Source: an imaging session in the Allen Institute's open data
# A steady film code, sharpened by running and blurred by a 4 Hz rhythm at rest

This mouse either ran hard for minutes or sat still for minutes, and it did both while one film played over and over. The same 2,750 neurons of its primary visual cortex therefore met the same pictures in very different states.

Their total activity changed only modestly between those states. What changed more was how the activity was spent. During running, neurons put more of it into their preferred moments of the film, and the sparse cells of layer 1 doubled their activity. During long rests, the circuit slipped into bursts of a shared rhythm, about four beats a second, which blurred its report of the screen. The film also shaped the running: with no task and no reward, the mouse sped up and braked at recurring points in it.

## The circuit and the experiment

Primary visual cortex receives the eye's signals through the thalamus, mainly in layer 4. Neurons in layers 2 and 3 combine those signals and pass them to other cortical areas. Above them lies layer 1, where long-range feedback meets the dendritic tips of deeper cells. Its few resident neurons are inhibitory. Every layer also receives modulators, such as acetylcholine and noradrenaline, whose release follows movement and arousal.

The animal was a five-month-old male expressing the calcium indicator jGCaMP8s in excitatory and inhibitory neurons alike, concentrated in their cell bodies. Eight planes, each 400 µm wide, were imaged 10.7 times a second at depths from 40 to 320 µm. They span layer 1, layers 2 and 3, and perhaps the top of layer 4. "Activity" below means firing estimated from calcium signals.

The session is labelled as the opening stage of a learning study. For 76 minutes the head-fixed mouse passively watched 55 clips shown once each, with 20 consecutive repeats of an 81-second film in the middle. It ran for 62% of the time, at a median of 38 cm/s. Most of its stillness during the repeated film came from one long rest. Neither the films nor any eye measurements were available, so the features that drove the cells are unknown, and arousal can only be inferred. All numbers come from this one session.

## 1. Neurons keep their preferred moments

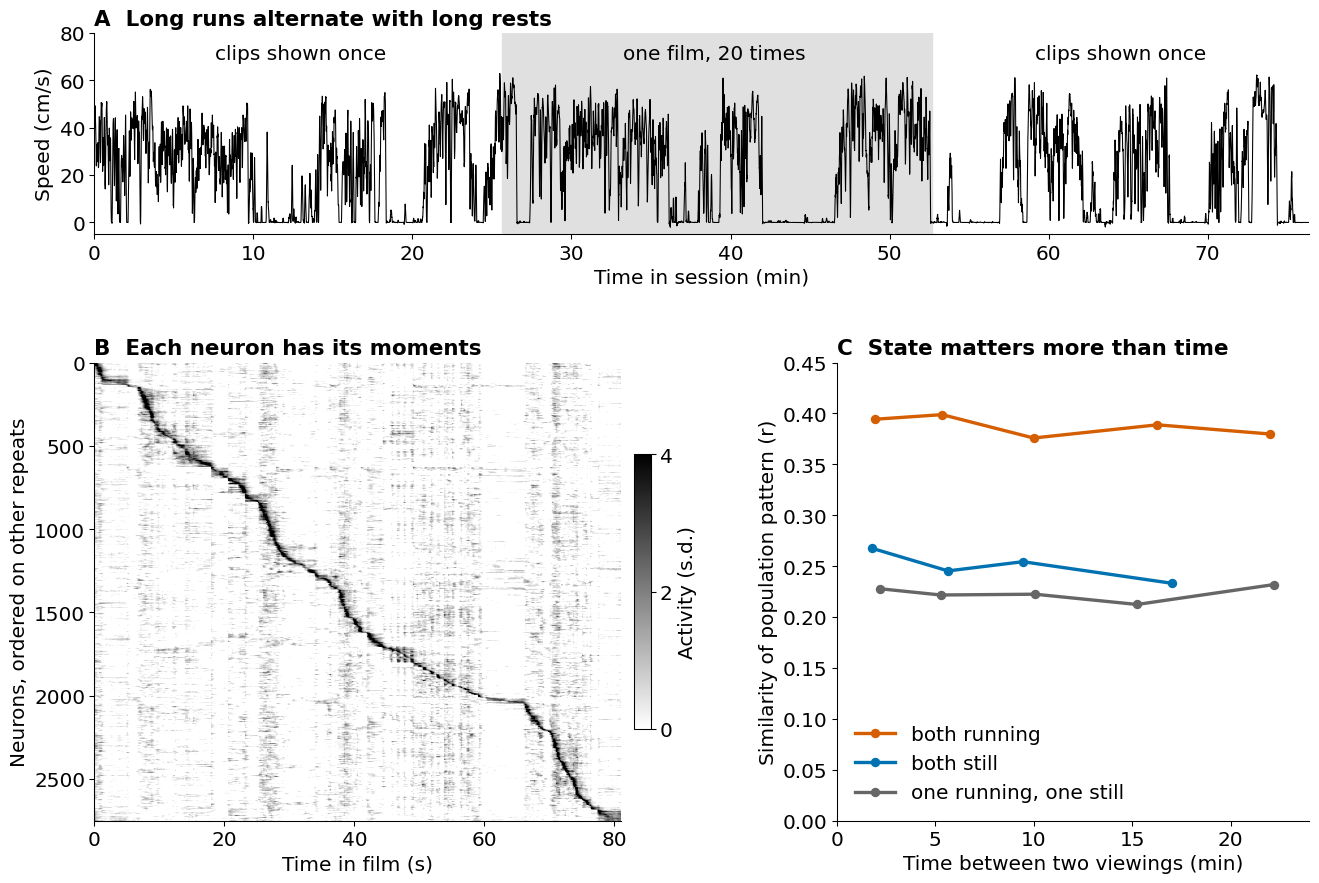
More than 99% of neurons followed the repeated film better than chance. The median neuron's response correlated at 0.36 between two single viewings, and still at 0.34 with the signal of the surrounding tissue removed. Responses were sparse (panel B). Counted in half-second steps, a typical cell spent only 2.5 of the 81 seconds above half its peak, and about 3% of cells were that active at any moment.

Preferences held. A neuron's average response over four early viewings correlated at 0.77 with its average over four late ones, 19 minutes on. Two sets that mixed early and late viewings agreed no better. While the mouse ran, the population pattern for a given moment was almost as similar across 22 minutes (0.38) as across two (0.39; panel C). Repetition brought no overall fading either. Responses down to 160 µm stayed within 4% of their early size. Those at 320 µm grew by 37%, but by only 10% in raw fluorescence, and nearly every deep cell also brightened. An optical change is likely, although the focus ended within 4 µm of where it began.

This is what fixed input connections and a high firing threshold should produce: each cell fires only when the film matches its receptive field well. Other work finds that film responses drift over weeks (Marks and Goard, 2021). Little of that showed within half an hour.

## 2. Long rest releases a shared 4 Hz rhythm

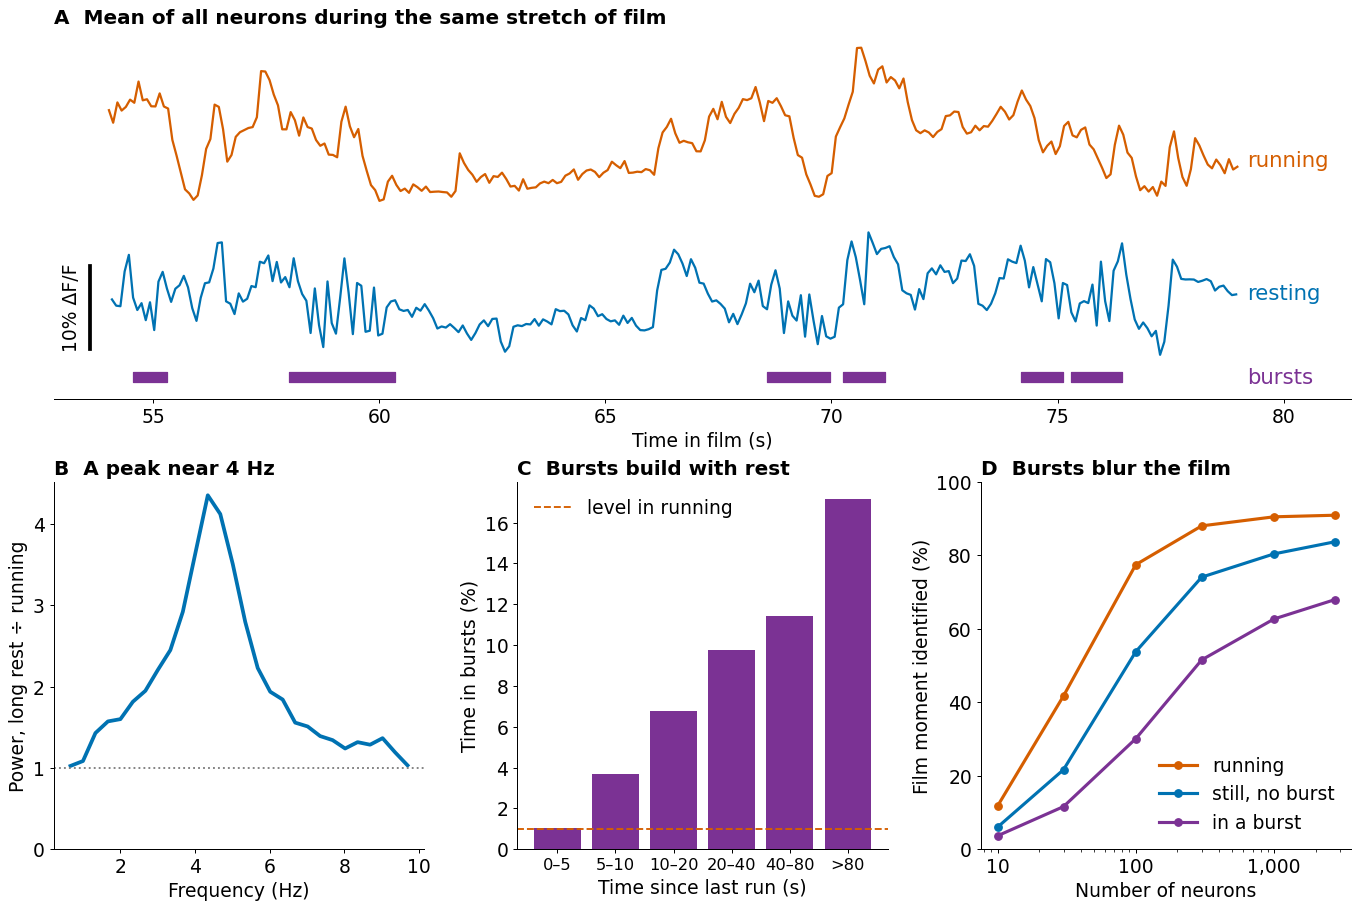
Panel A shows the whole population during one stretch of film, seen twice. During running, activity rises and falls with the film. At rest the same outline is present, but it breaks repeatedly into rapid beats.

Once the mouse had been resting for 20 seconds, population fluctuations at 4.3 Hz carried about four times the power they had during running (panel B). The rhythm came in bursts, defined as periods when fast fluctuations exceeded a level reached for only 1% of running time. A typical burst lasted about a second and the longest 3.6 seconds. Together they filled 12% of the 12 minutes of long rest.

Stopping did not switch the rhythm on. Bursts occupied 1% of the first five seconds after a run, 7% of the time from 10 to 20 seconds, and 17% beyond 80 seconds (panel C). The first figure comes mostly from brief pauses and the last from only three rests. Within long rests the share rose from 3% to about 9% by 20 seconds, then changed little for a minute. Three of the 13 longest rests showed no excess rhythm after their first 20 seconds. Bursts were also rarer in the first 19 minutes of the session, filling 3% of comparable rest against 8–13% later. Stillness seems to permit the rhythm, while something slower, perhaps falling arousal, decides whether it comes.

Participation was broad, although each cell's coupling was weak. Some 76% of neurons fluctuated measurably in step with cells in other planes, and none in opposition. The share rose from 48% at 40 µm to 93% at 320 µm, but stray light from neighbours may explain most of that gradient. With the surrounding signal subtracted in full, about half of neurons still took part, from 44% at the top to 59% at the bottom.

Movement of the brain is an unlikely source. In resting bursts the wheel was motionless 98% of the time, and a shift of focus should brighten some cells while dimming others. The beat was larger in cell bodies than in their surroundings for 88% of neurons, and about four times larger when a neuron was active than when it was quiet. Because the planes were scanned in four successive pairs, they jointly sampled the tissue 43 times a second, which argues against a faster signal, such as the heartbeat, posing as a slow one.

Electrical recordings have described a 3–5 Hz rhythm in mouse visual cortex and tied it to the loop between thalamus and cortex (Nestvogel and McCormick, 2022), though its origin is debated. The bursts here are probably that rhythm. Familiar stimuli can induce a similar oscillation (Gao and colleagues, 2021). Here the bursts also occurred during clips shown only once, so repetition within the session was not required.

## 3. Bursts blur the film without silencing the cortex

The population's report of the screen can be scored by how often its activity identifies the correct half-second of film, out of 162, on a held-out viewing. A random set of 100 neurons was right 77% of the time during running, 54% during stillness without a burst, and 30% during a burst (panel D). All 2,750 together scored 91%, 84% and 68%. Chance is below 1%. The reference viewings were mostly running ones, but the order held when each state was judged against equally many of its own.

Bursts did not merely fall on difficult scenes. At the very same film moments, 100 neurons scored 32% in a burst and 54% on still viewings without one. Accuracy fell in 27 of 29 bursts, most of them from the same long rest. Mean activity, however, was only 8% lower.

The neurons thus kept firing, but their firing said less about the picture. The beats repeated their timing only loosely between viewings, with a correlation of 0.27. A plausible mechanism is that the rhythm alternately opens and closes the whole circuit largely on its own schedule, so that a preferred feature arriving in a trough is lost. This agrees with the report that 3–5 Hz swings in membrane potential reduce visual responsiveness (Einstein and colleagues, 2017). Pooling more neurons recovers only part of the loss: even the whole population made twice as many errors in a burst.

## 4. Running raises the peaks and lowers the floor

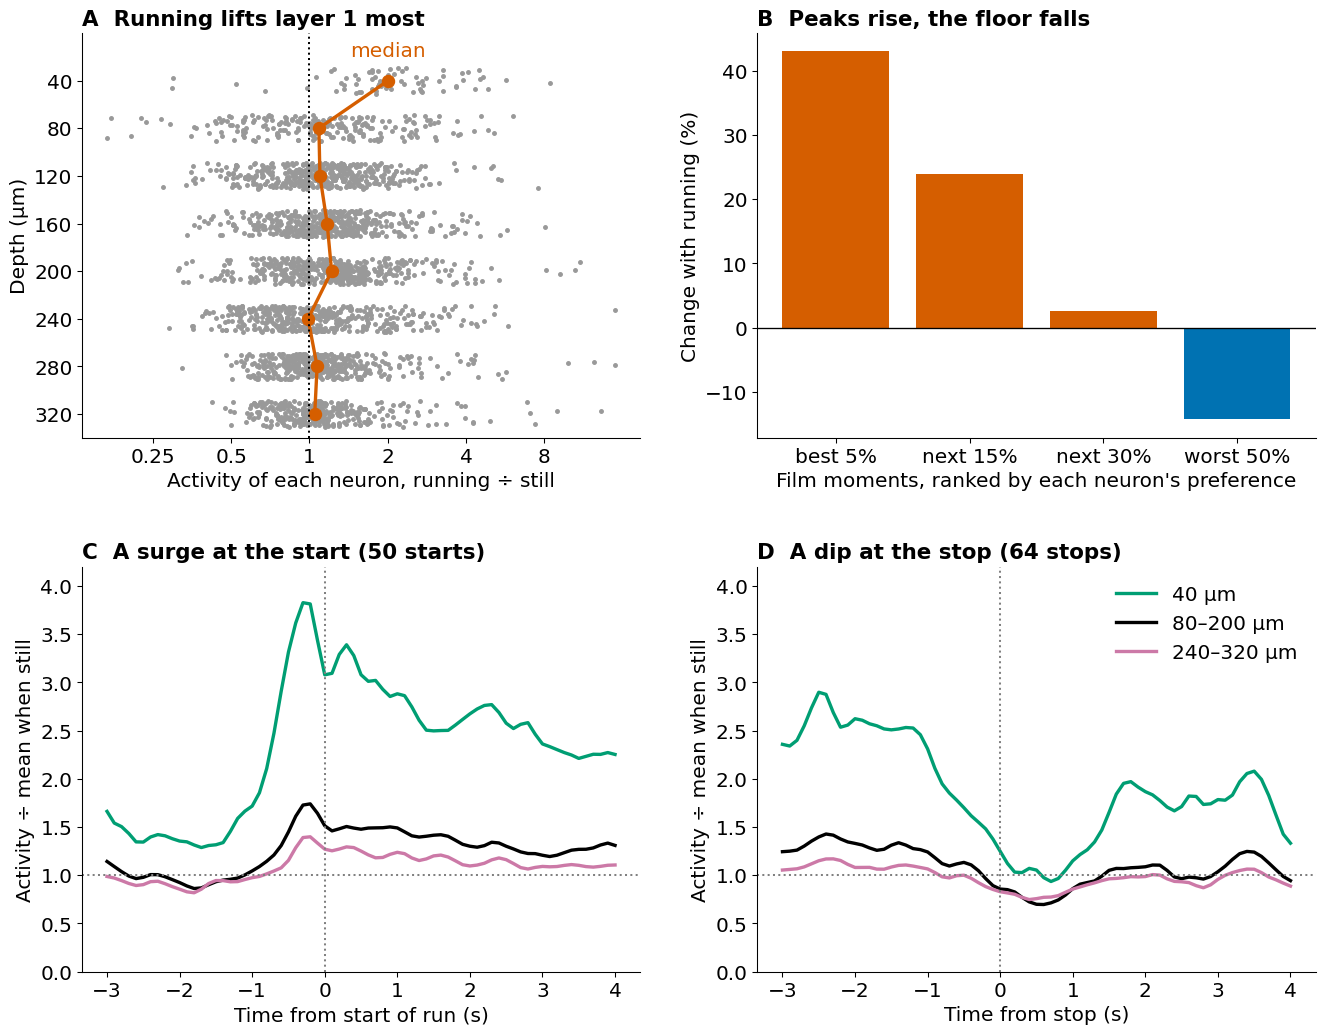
Running is well known to strengthen visual responses in mice. Here its effect on the total was modest. At matched moments of the repeated film, mean activity was 12% higher than during stillness. During the once-only clips, where scenes cannot be matched, it was 24% higher.

The average hides a redistribution (panel B). In each neuron's best 5% of film moments, chosen on separate viewings, running raised activity by 43%. In its worst half, running lowered activity by 14%. Plain fluorescence showed the same reversal. When each state was allowed its own best and worst moments, the peaks were 48% higher during running and the floor 24% lower. Multiplying every response by one factor cannot do this.

The code was also more repeatable. Population patterns for the same moment correlated at 0.39 between two running viewings and 0.25 between two still ones. A running and a still viewing matched at only 0.22. If rest simply added noise to an unchanged pattern, that figure should be about 0.31, so the pattern itself also shifts with state. Running therefore does not simply sharpen the resting preferences. The moments a cell favoured at rest gained only 18%, and those it neglected at rest gained 7%.

Individual neurons had consistent dispositions. Running more than doubled the activity of 13% and more than halved that of 4%. During the other clips, all of the first group were again enhanced, and 91% of the second were again suppressed.

Stronger excitation combined with stronger inhibition could give higher peaks and a lower floor, since good inputs would win by more and poor ones would be held below threshold. Running is known to recruit all three major classes of inhibitory neuron during visual stimulation (Pakan and colleagues, 2016). The eye remains an untested rival. A different pupil size or gaze direction would change the retinal image, and could explain both the sharpening and the shift in pattern.

## 5. Layer 1 signals whether the mouse is running

The 67 neurons at 40 µm stood apart (panel A). Running doubled the activity of the median cell there, against a 10% rise for the median cell below. Half of them more than doubled, compared with 12% of deeper neurons. The change with depth was abrupt, and by 80 µm the median rise was already down to 9%. Summed activity rose 2.6-fold at 40 µm, 20% at 80–200 µm and only 2–9% at 240–320 µm, depending on which viewings are compared.

Steady speed mattered little to these cells. Their activity was about twice its resting level at 5–20 cm/s, and 2.2 times above 50 cm/s, but it surged nearly fourfold as a run began (panel C). They also followed the film, though less reliably than deeper cells (0.26 against 0.36 between viewings).

The effect recurred during the once-only clips and held in the brighter half of the cells. In raw fluorescence, the margin by which these cell bodies outshone their surroundings grew by 27%, against 4% or less in deeper planes. Low resting activity inflates ratios, but similarly quiet cells at greater depth rose only 1.4-fold.

Their position suggests that these are inhibitory interneurons, although no marker confirms it. Lamp5 interneurons, the class that dominates layer 1, are on average more active during running (Bugeon and colleagues, 2022). In auditory cortex, layer 1 interneurons impose prolonged inhibition on the distal dendrites of pyramidal cells (Abs and colleagues, 2018). One guess is that modulatory input recruits them during running, and that they then help lower the floor of activity in the cells beneath. The recording shows only that the two changes occur together.

## 6. Starting and stopping matter more than speed

Below layer 1, the largest effects of movement on mean activity were brief. Across 50 starts, population activity peaked at 1.65 times its still level about 0.2 seconds before the wheel passed 5 cm/s (panel C). It rose in 45 of the 50.

Stops produced an undershoot (panel D). In the first second after 64 stops, activity was 35% lower than just before, and 23% below its average during stillness. The film does not account for this. For the 19 stops within the repeated film, activity was 19% below the response to those same frames on other still viewings. The quick rebound partly reflects new runs, since half the stops ended within four seconds. When the mouse stayed still, activity remained about a tenth below its resting average for several seconds.

The same held in mid-run. With the film's average effect removed, activity was 1.34 times its resting level during hard acceleration, 1.10 at steady speed and 0.95 during hard braking. Going from a slow steady pace to a fast one moved it only from 1.05 to 1.13 (from 1.17 to 1.36 in the unmatched once-only clips). Some 41% of neurons were measurably more active with acceleration and 1% less, a one-sidedness that tissue displacement would not easily produce.

The cortex may be receiving a brief signal tied to the drive to move, from motor areas or from modulatory nuclei. Its sudden withdrawal, while inhibition or adaptation lingers, would explain the undershoot. Eye and body movements that accompany starts could contribute too.

## 7. The film paces the mouse

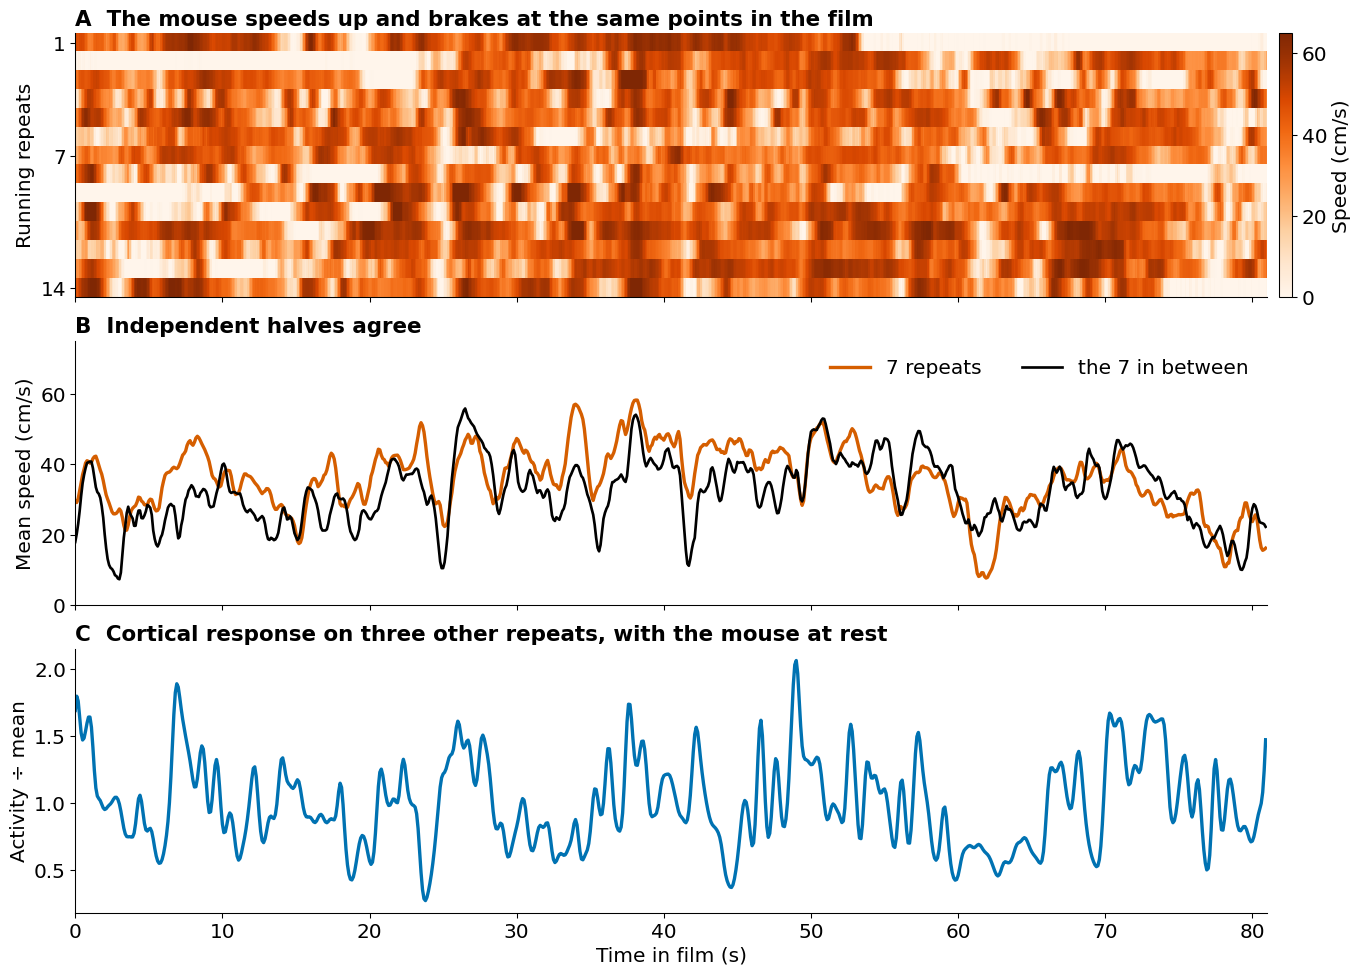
The wheel had no control over the screen, yet running was partly locked to the film. Across the 14 viewings spent mostly running, average speed ranged from 13 to 56 cm/s depending on the moment. The mouse tended to brake near 25, 42 and 61 seconds and to sprint near 26 and 38 seconds (panel A).

Any two viewings agreed only modestly, with a correlation of 0.15, but 99% of time-shifted comparisons gave about 0.05 or less. Averages of two independent sets of seven viewings correlated at 0.65 (panel B). The locking did not habituate. It was 0.11 among five early running viewings and 0.30 among five late ones, though so few viewings cannot establish learning.

Three viewings spent almost entirely at rest show the cortical response to the film with little movement mixed in (panel C). That response correlated at 0.36 with the speed the mouse adopted on the other viewings, at the best offset, with the cortex leading by 0.6 seconds. Offsets of more than five seconds never exceeded 0.26. Scenes that drove this patch of cortex strongly thus tended to be followed by faster running.

Cortex need not be the cause. The superior colliculus receives the same scenes and supports innate visual reactions such as brief arrest. The result does mean that running is not independent of the stimulus, even in passive viewing. Some of what looks like a running signal in visual cortex can be a response to the scene that prompted the run.

## 8. Cuts excite the cortex briefly

When one clip gave way to a new one, population activity jumped by 84% within 0.1–0.2 seconds and was back near its previous level by half a second. It rose at 43 of 54 such cuts. A sudden new image probably excites many receptive fields at once, before inhibition and adaptation catch up. The clips seem to contain further cuts, since similar jumps fell on their whole seconds 2.5 times as often as halfway between.

Cuts had no consistent effect on running. At the 38 changes of clip that found the mouse running, it slowed by an average of 8 cm/s over the next 1–2.5 seconds, against 2 cm/s at comparable moments elsewhere (p = 0.01). But it did not slow after the presumed cuts within clips, and it sped up by 5 cm/s when the repeated film restarted.

The start and end of the whole programme were each seen once. The first clip drove the largest population response of the session, lifting mean fluorescence from 4% to 30% above baseline. When the last clip ended, it fell from 8% to 2% over the following seconds, with no population-wide off response. That single event suggests that film was still sustaining much of the circuit's activity after 76 minutes, with the mouse at rest.

